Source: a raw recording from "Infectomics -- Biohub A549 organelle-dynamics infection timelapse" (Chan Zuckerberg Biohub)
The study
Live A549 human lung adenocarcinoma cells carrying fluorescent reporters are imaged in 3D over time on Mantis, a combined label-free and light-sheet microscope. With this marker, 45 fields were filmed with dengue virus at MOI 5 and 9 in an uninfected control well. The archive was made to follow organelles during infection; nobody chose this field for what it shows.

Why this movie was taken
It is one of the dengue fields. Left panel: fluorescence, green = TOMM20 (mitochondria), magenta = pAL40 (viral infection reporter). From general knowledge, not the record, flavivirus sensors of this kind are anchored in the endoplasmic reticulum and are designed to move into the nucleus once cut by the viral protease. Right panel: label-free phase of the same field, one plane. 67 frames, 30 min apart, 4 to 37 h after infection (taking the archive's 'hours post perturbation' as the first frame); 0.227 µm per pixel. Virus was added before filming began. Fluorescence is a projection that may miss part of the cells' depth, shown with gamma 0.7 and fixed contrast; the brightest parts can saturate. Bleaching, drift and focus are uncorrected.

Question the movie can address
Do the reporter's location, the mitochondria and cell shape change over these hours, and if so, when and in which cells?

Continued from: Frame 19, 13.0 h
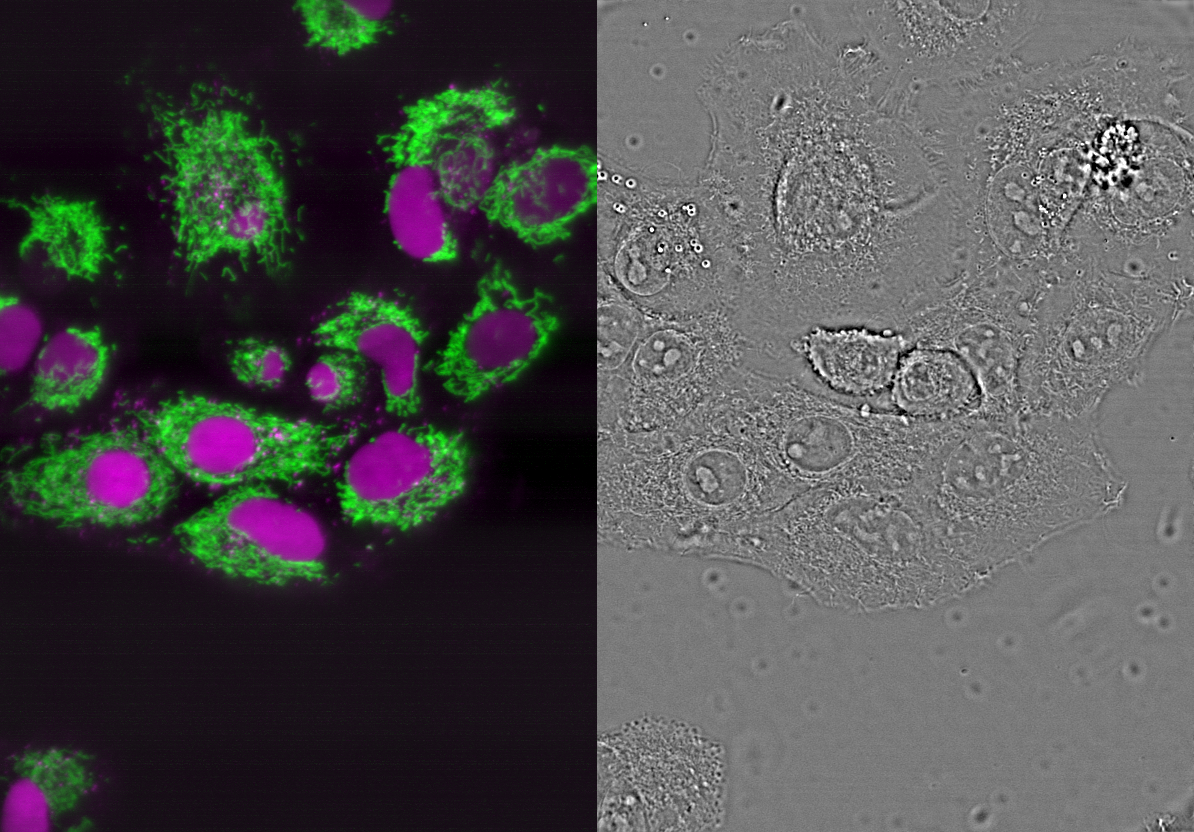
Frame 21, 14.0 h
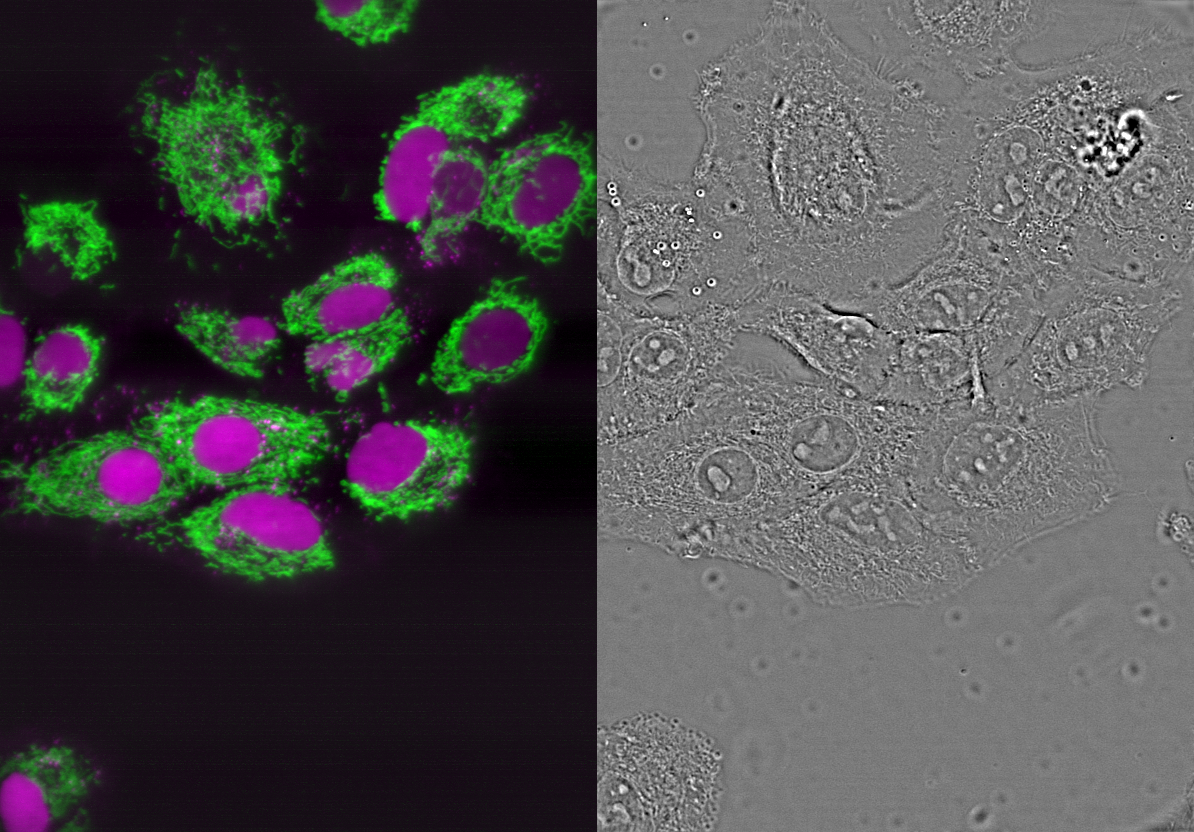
The two daughters are returning to interphase. Within an hour they go from refractile spheres to flattened, angular cells with nucleoli, and their mitochondria lengthen and spread, the outer daughter stretching into a spindle shape. This speed suggests that adhesion and cytoskeletal reassembly work normally despite reporter-filled nuclei. The inner daughter's nucleus looks lobed, but mitochondria crossing it in the projection could create that appearance.

The neighbour on their inner side shows a mechanical effect of the division. Its nucleus, bent into a kidney shape against the rounded cell at 13.0 h, is oval by 13.5 h as the daughter flattens. Released compression is the simplest explanation, so this deformation was probably not viral damage.

In the upper right, a cell with a dim nucleus extends a mitochondria-bearing process, while the dead remnant persists nearby. No further nucleus clearly fills with pAL40, and bright ones stay bright amid filamentous mitochondria, so reporter accumulation still has no visible mitochondrial cost.

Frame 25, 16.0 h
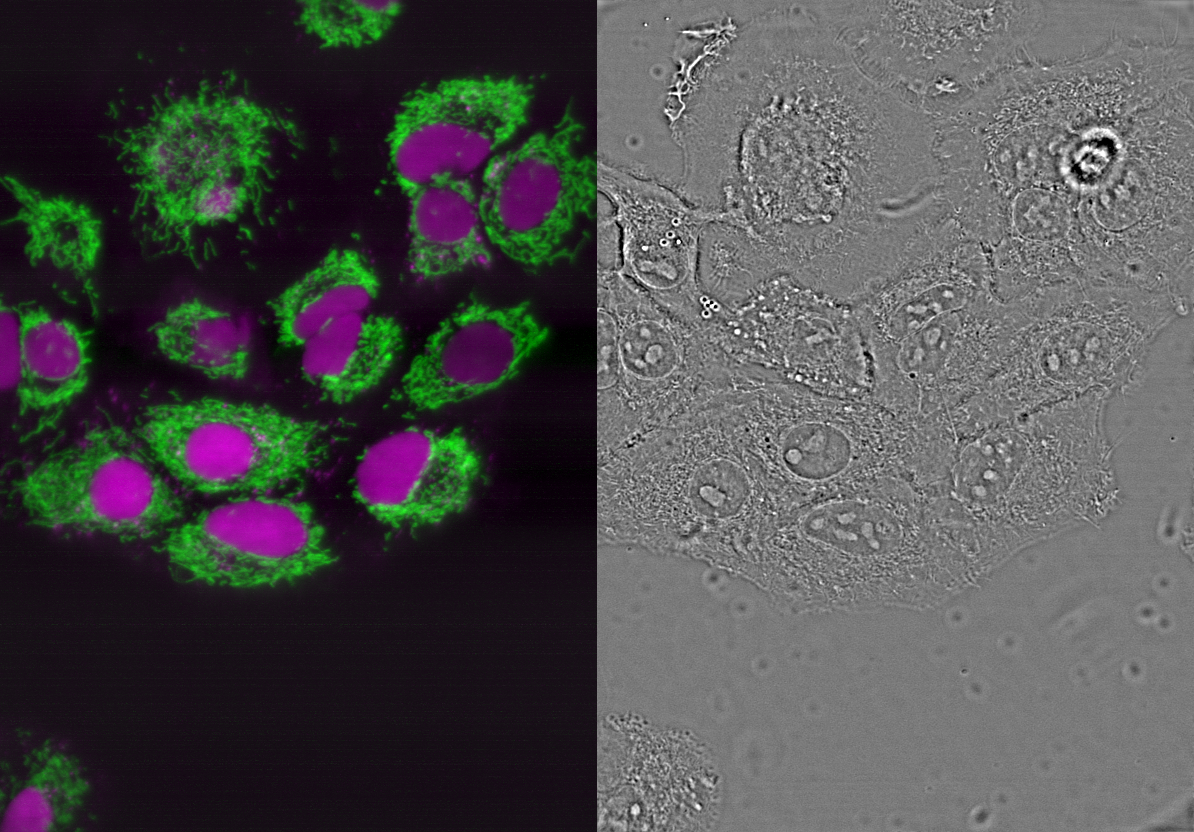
The inner daughter completes its nuclear recovery: by 14.5 h the lobed outline has become a smooth, pAL40-filled oval, so mitochondria crossing it probably did create that appearance. By 16.0 h this nucleus presses against that of the cell above, with mitochondria gathered on opposite outer sides. Nuclear repositioning in crowded, migrating cells would explain this; the two separate mitochondrial networks argue against fusion. The outer daughter shortens from its spindle and becomes broad, with a ruffled, vesicle-lined edge at 16.0 h. Its blurred nuclear reporter could reflect movement or leakage, but nucleoli remain visible.

In the upper right, the small middle cell's nucleus gains pAL40, although retreating mitochondria also unmask it. The dead remnant condenses into a rounder body, and engulfment by a neighbour is possible but unproven. The stretching cell at the left keeps an almost reporter-free nucleus, but it has carried almost no pAL40 in its cytoplasm either since 4 h, so a dark nucleus says little about whether it is infected. Most networks remain filamentous; one bright-nucleus cell's hazier mitochondria could be defocus.

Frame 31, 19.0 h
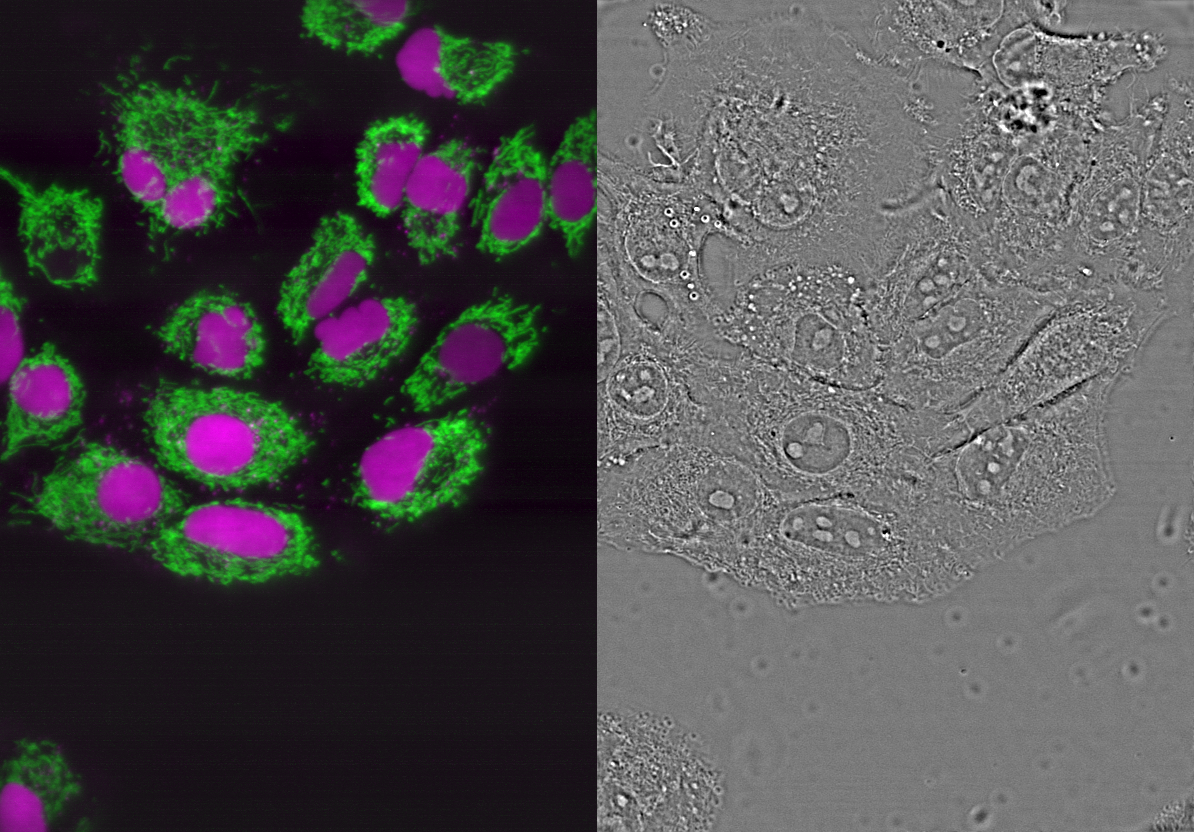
Two neighbouring cells in the upper right divide one after the other, so cells with pAL40-filled nuclei are still cycling. The right-hand cell rounds by 17.0 h, losing nuclear reporter and scattering its mitochondria, and is two cells by 17.5 h. The upper cell is then a sphere with short mitochondria and a probable chromosome plate; it divides by 18.0 h. All four daughters have reporter-filled nuclei and renewed filamentous networks by 19.0 h, again fitting re-import rather than new cleavage.

In the multinucleate cell, two reporter-filled nuclei emerge at the edge of the mitochondrial mass, further favouring repositioning. The vesicle-lined outer daughter shows a pAL40-filled bulge beside its nucleus from 16.5 h, leaving a lobed nucleus at 19.0 h; nuclear herniation or squeezing during migration could explain this. The inner daughter's nucleus parts from its neighbour's, weakening fusion further.

The stretching left cell, which barely expresses the reporter, stays dark and so remains uninformative about infection. Networks stay filamentous, with no virus-like collapse.

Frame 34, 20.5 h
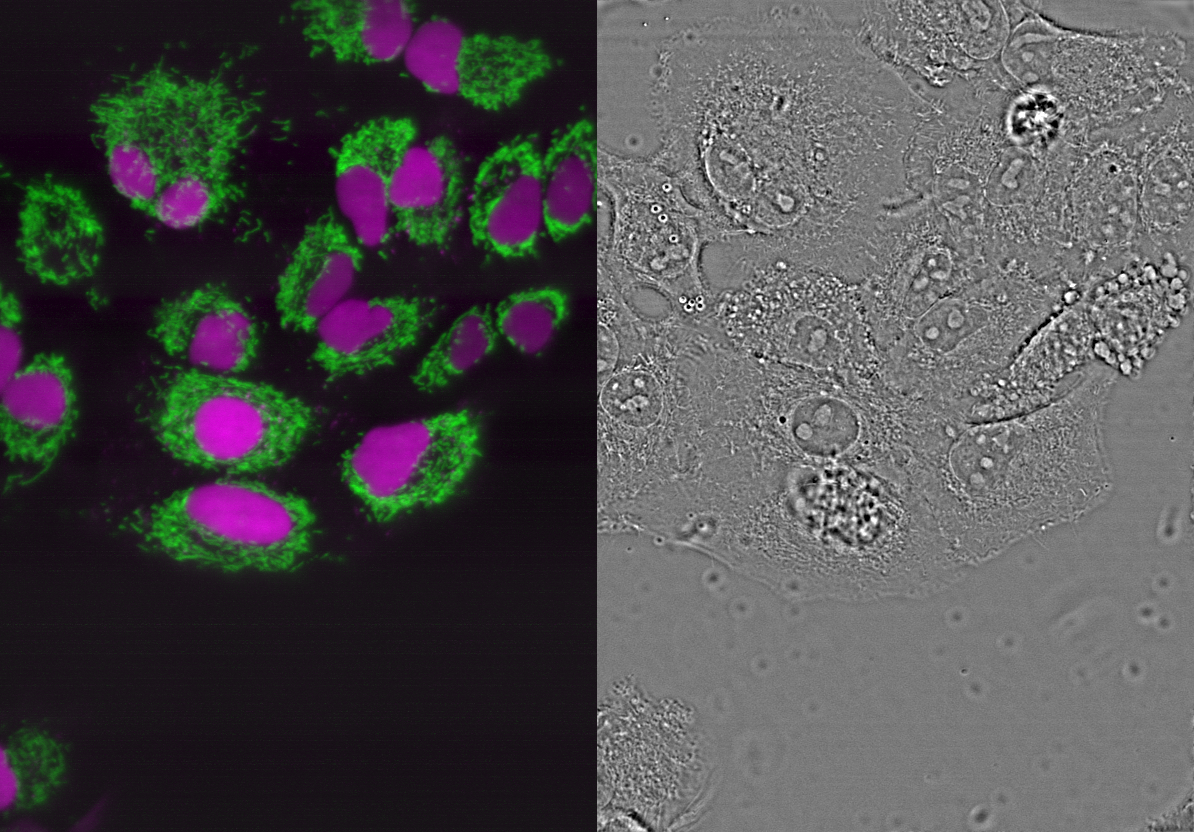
A reporter-positive cell at the left of the lower cluster dies abruptly. At 19.5 h it still has a pAL40-filled nucleus and a mitochondrial network; by 20.0 h both signals are gone, and a dense granular body lies over its inner neighbour, whose own nucleus and mitochondria stay intact. The body is most likely the dead cell's remnant, pulled or carried onto that neighbour. Loss of both reporters suggests membrane rupture or proteolysis, though a remnant above the imaged depth could also look dark. The network was slightly hazy beforehand but not visibly fragmented. Virus-induced death is plausible; equally bright neighbours survive, so reporter level alone does not predict it.

At the right edge, a dimmer-nucleus cell rounds by 19.5 h and divides by 20.0 h. Its daughters respread by 20.5 h with elongating mitochondria and refilled nuclei; blebbing of the outer one may be normal post-mitotic cortical activity or early stress.

The vesicle-lined cell's lobed nucleus smooths, favouring reversible deformation over lasting herniation. The left cell's nucleus remains nearly empty.

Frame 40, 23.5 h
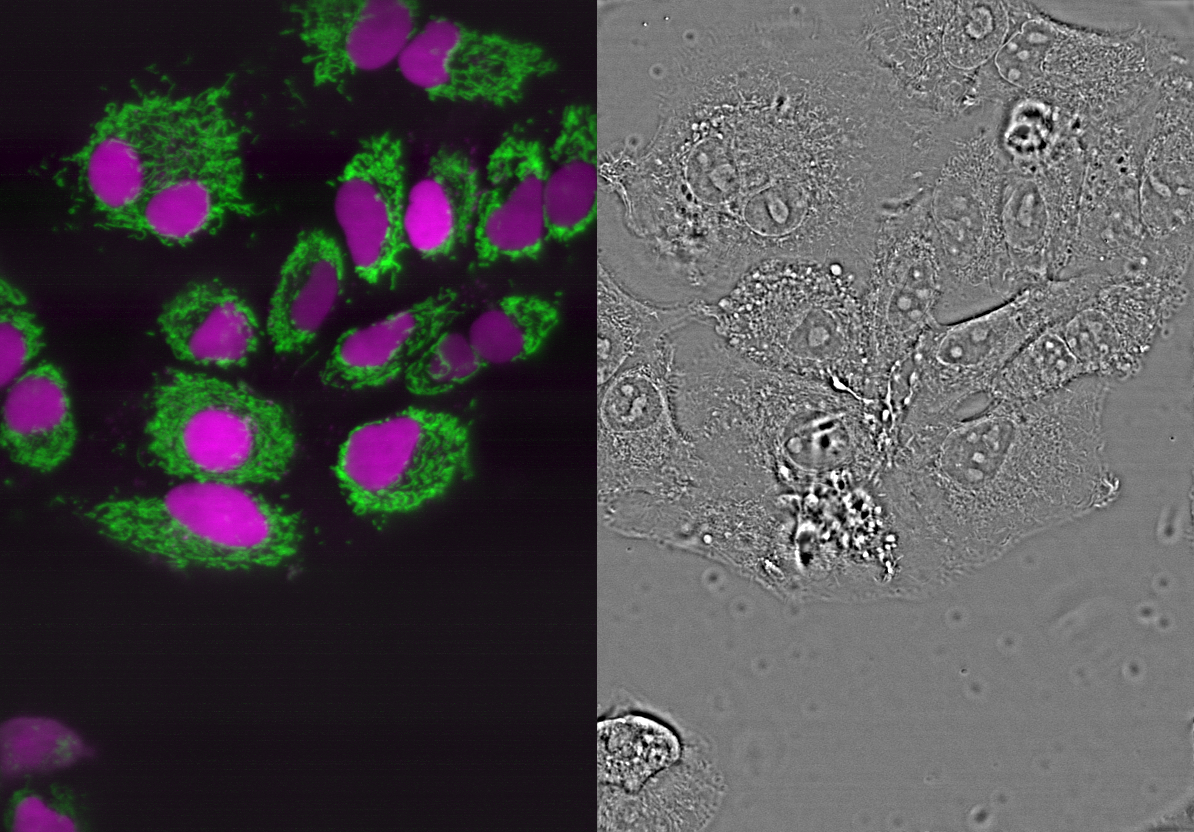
The nearly reporter-free left cell dies. It is still spread with filamentous mitochondria at 21.5 h. By 22.0 h it has contracted into a blebbed granular body, leaving only a trace of TOMM20; a small clump of punctate TOMM20 shows again at 22.5 h, then is gone by 23.0 h. Apoptosis is likely, and the flicker probably reflects the body moving through the imaged depth. Its debris ends beside the multinucleate cell, where uptake is possible. Because this cell has carried almost no pAL40 in any compartment since 4 h, its dark nucleus cannot tell infection from bystander death or unrelated stress.

At the lower left, a cell is probably dying too. It contracts with blebs at 21.5 h, its nucleus condenses into a small, very bright pAL40 body at 22.0 h, and from 22.5 h the reporter spreads through the rounded body while TOMM20 becomes a hazy remnant. Condensation followed by loss of the nuclear barrier fits apoptosis better than mitosis, and no division follows over about 1.5 h.

The right-edge daughters flatten and lose their blebs, favouring normal post-mitotic activity. The multinucleate cell's nuclei and one upper-right nucleus brighten, the former partly through unmasking, while surviving networks stay filamentous.

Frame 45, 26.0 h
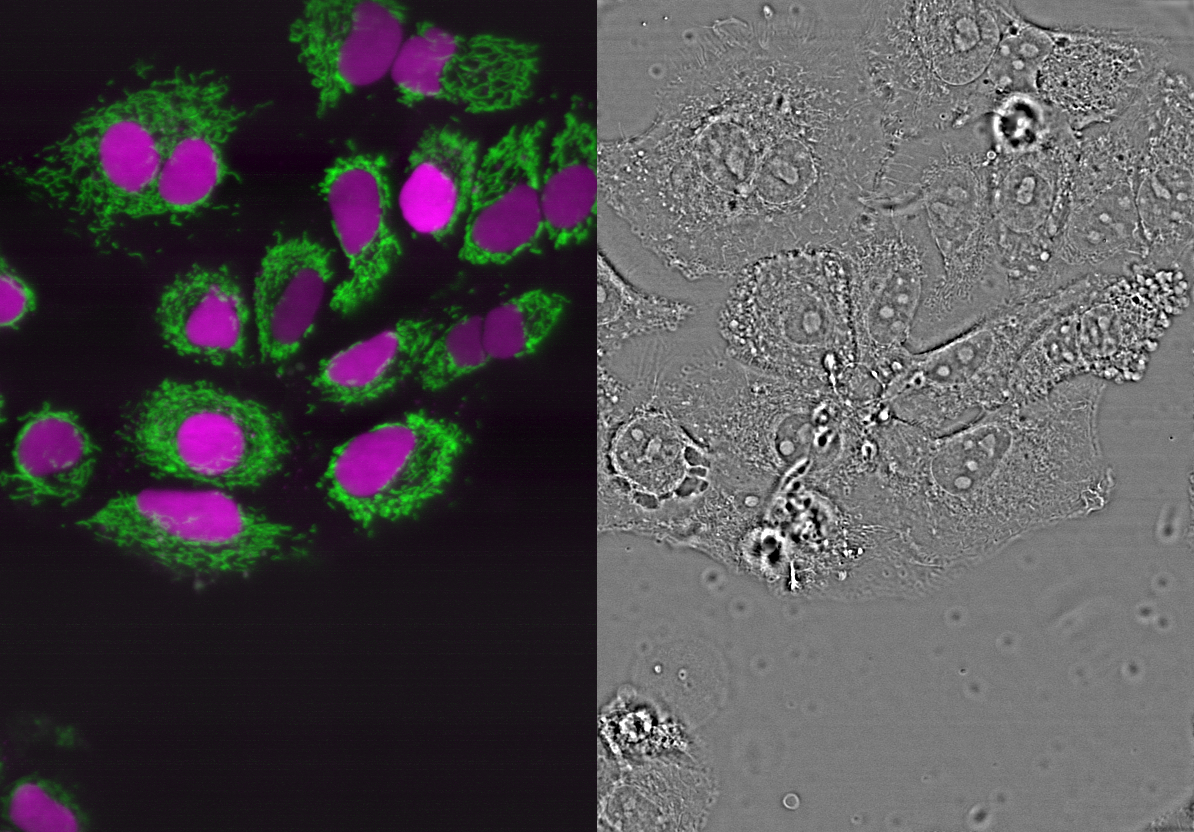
The lower-left cell's death proceeds to membrane failure. It blebs at 24.0 h and swells a large, thin-walled balloon by 24.5 h as pAL40 fades, leaving a granular remnant with a trace of TOMM20 by 25.0 h. That sequence suggests late membrane rupture, perhaps following apoptosis. The cell below it keeps its reporter-filled nucleus; a viral cause remains plausible but unproven.

At the left edge, a cell's pAL40 spreads out of the nucleus at 24.0 h. By 25.0 h an angular cell with a compact filled nucleus appears there, so a division partly outside the field is likely. Its lower neighbour contracts, drawing mitochondria into a tight perinuclear ring, and by 25.5 h clear compartments surround it. Retraction gaps or vacuoles, from stress or pre-mitotic rounding, could explain this; nucleoli remain visible.

The outer right-hand daughter grows prominent blebs again from 25.0 h, so post-mitotic activity no longer suffices as an explanation, although its mitochondria remain filamentous. In the upper right, the cell beside the dead remnant turns granular at 26.0 h, with the first small clear compartments at its edge. Most other surviving networks stay filamentous.

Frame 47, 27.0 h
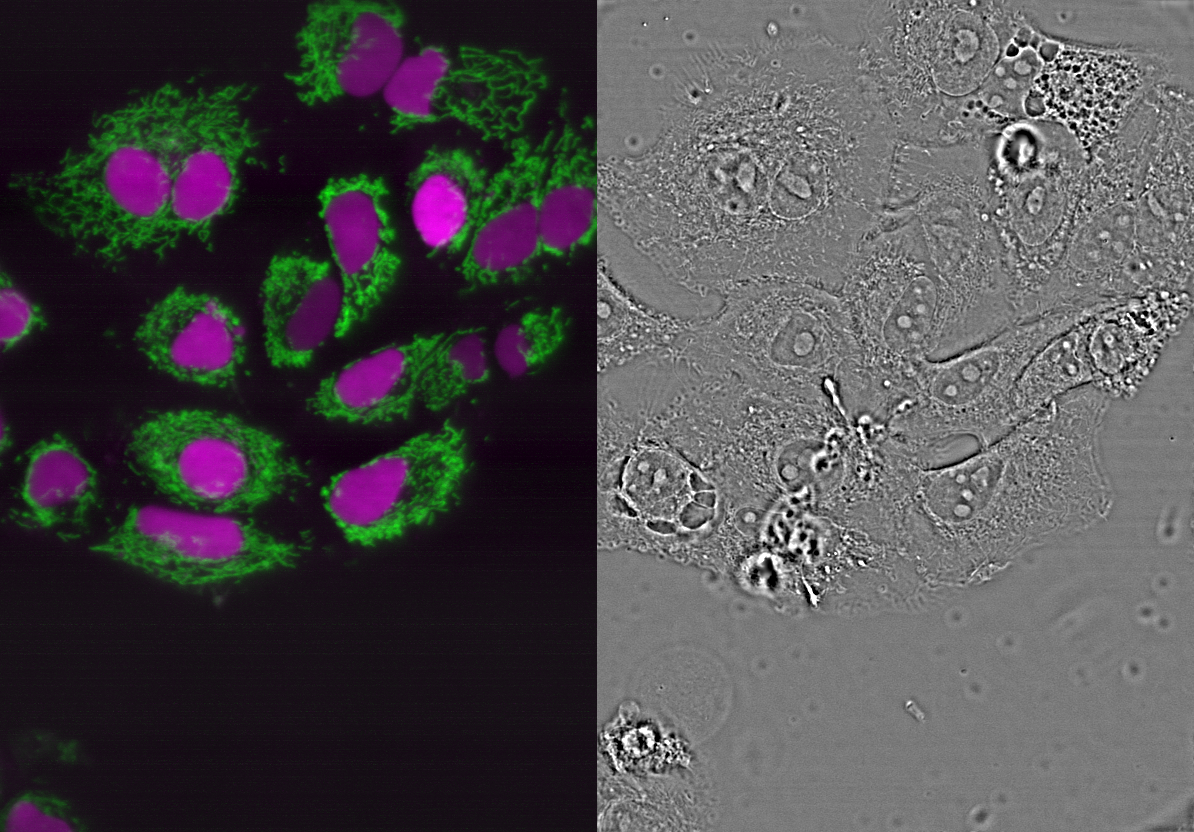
The cell beside the upper-right dead remnant vacuolates. The small clear compartments of 26.0 h pack its cytoplasm by 26.5 h, and by 27.0 h several next to the nucleus have enlarged. Its TOMM20 network becomes sparser and bends around clear spaces but stays filamentous, suggesting displacement rather than fragmentation. Its nucleus remains pAL40-filled. Swollen ER or endolysosomes, or lipid droplets, could explain this. ER-derived vacuolation is known in Zika infection [PMC6971992], and nothing similar appears in uninfected fields at these hours, but stress or uptake of the remnant is also possible.

The contracted left cell keeps its clear perinuclear compartments without rounding up. A pre-mitotic state is therefore less likely, leaving vacuoles or retraction gaps.

Blebbing elsewhere proves reversible. The vesicle-rimmed cell in the middle of the field smooths within 30 min, and the outer right-hand daughter's blebs shrink as its nucleus separates from its sister's. Actomyosin activity during movement probably explains both. Most other networks are unchanged, and the dim-nucleus cell remains dim.

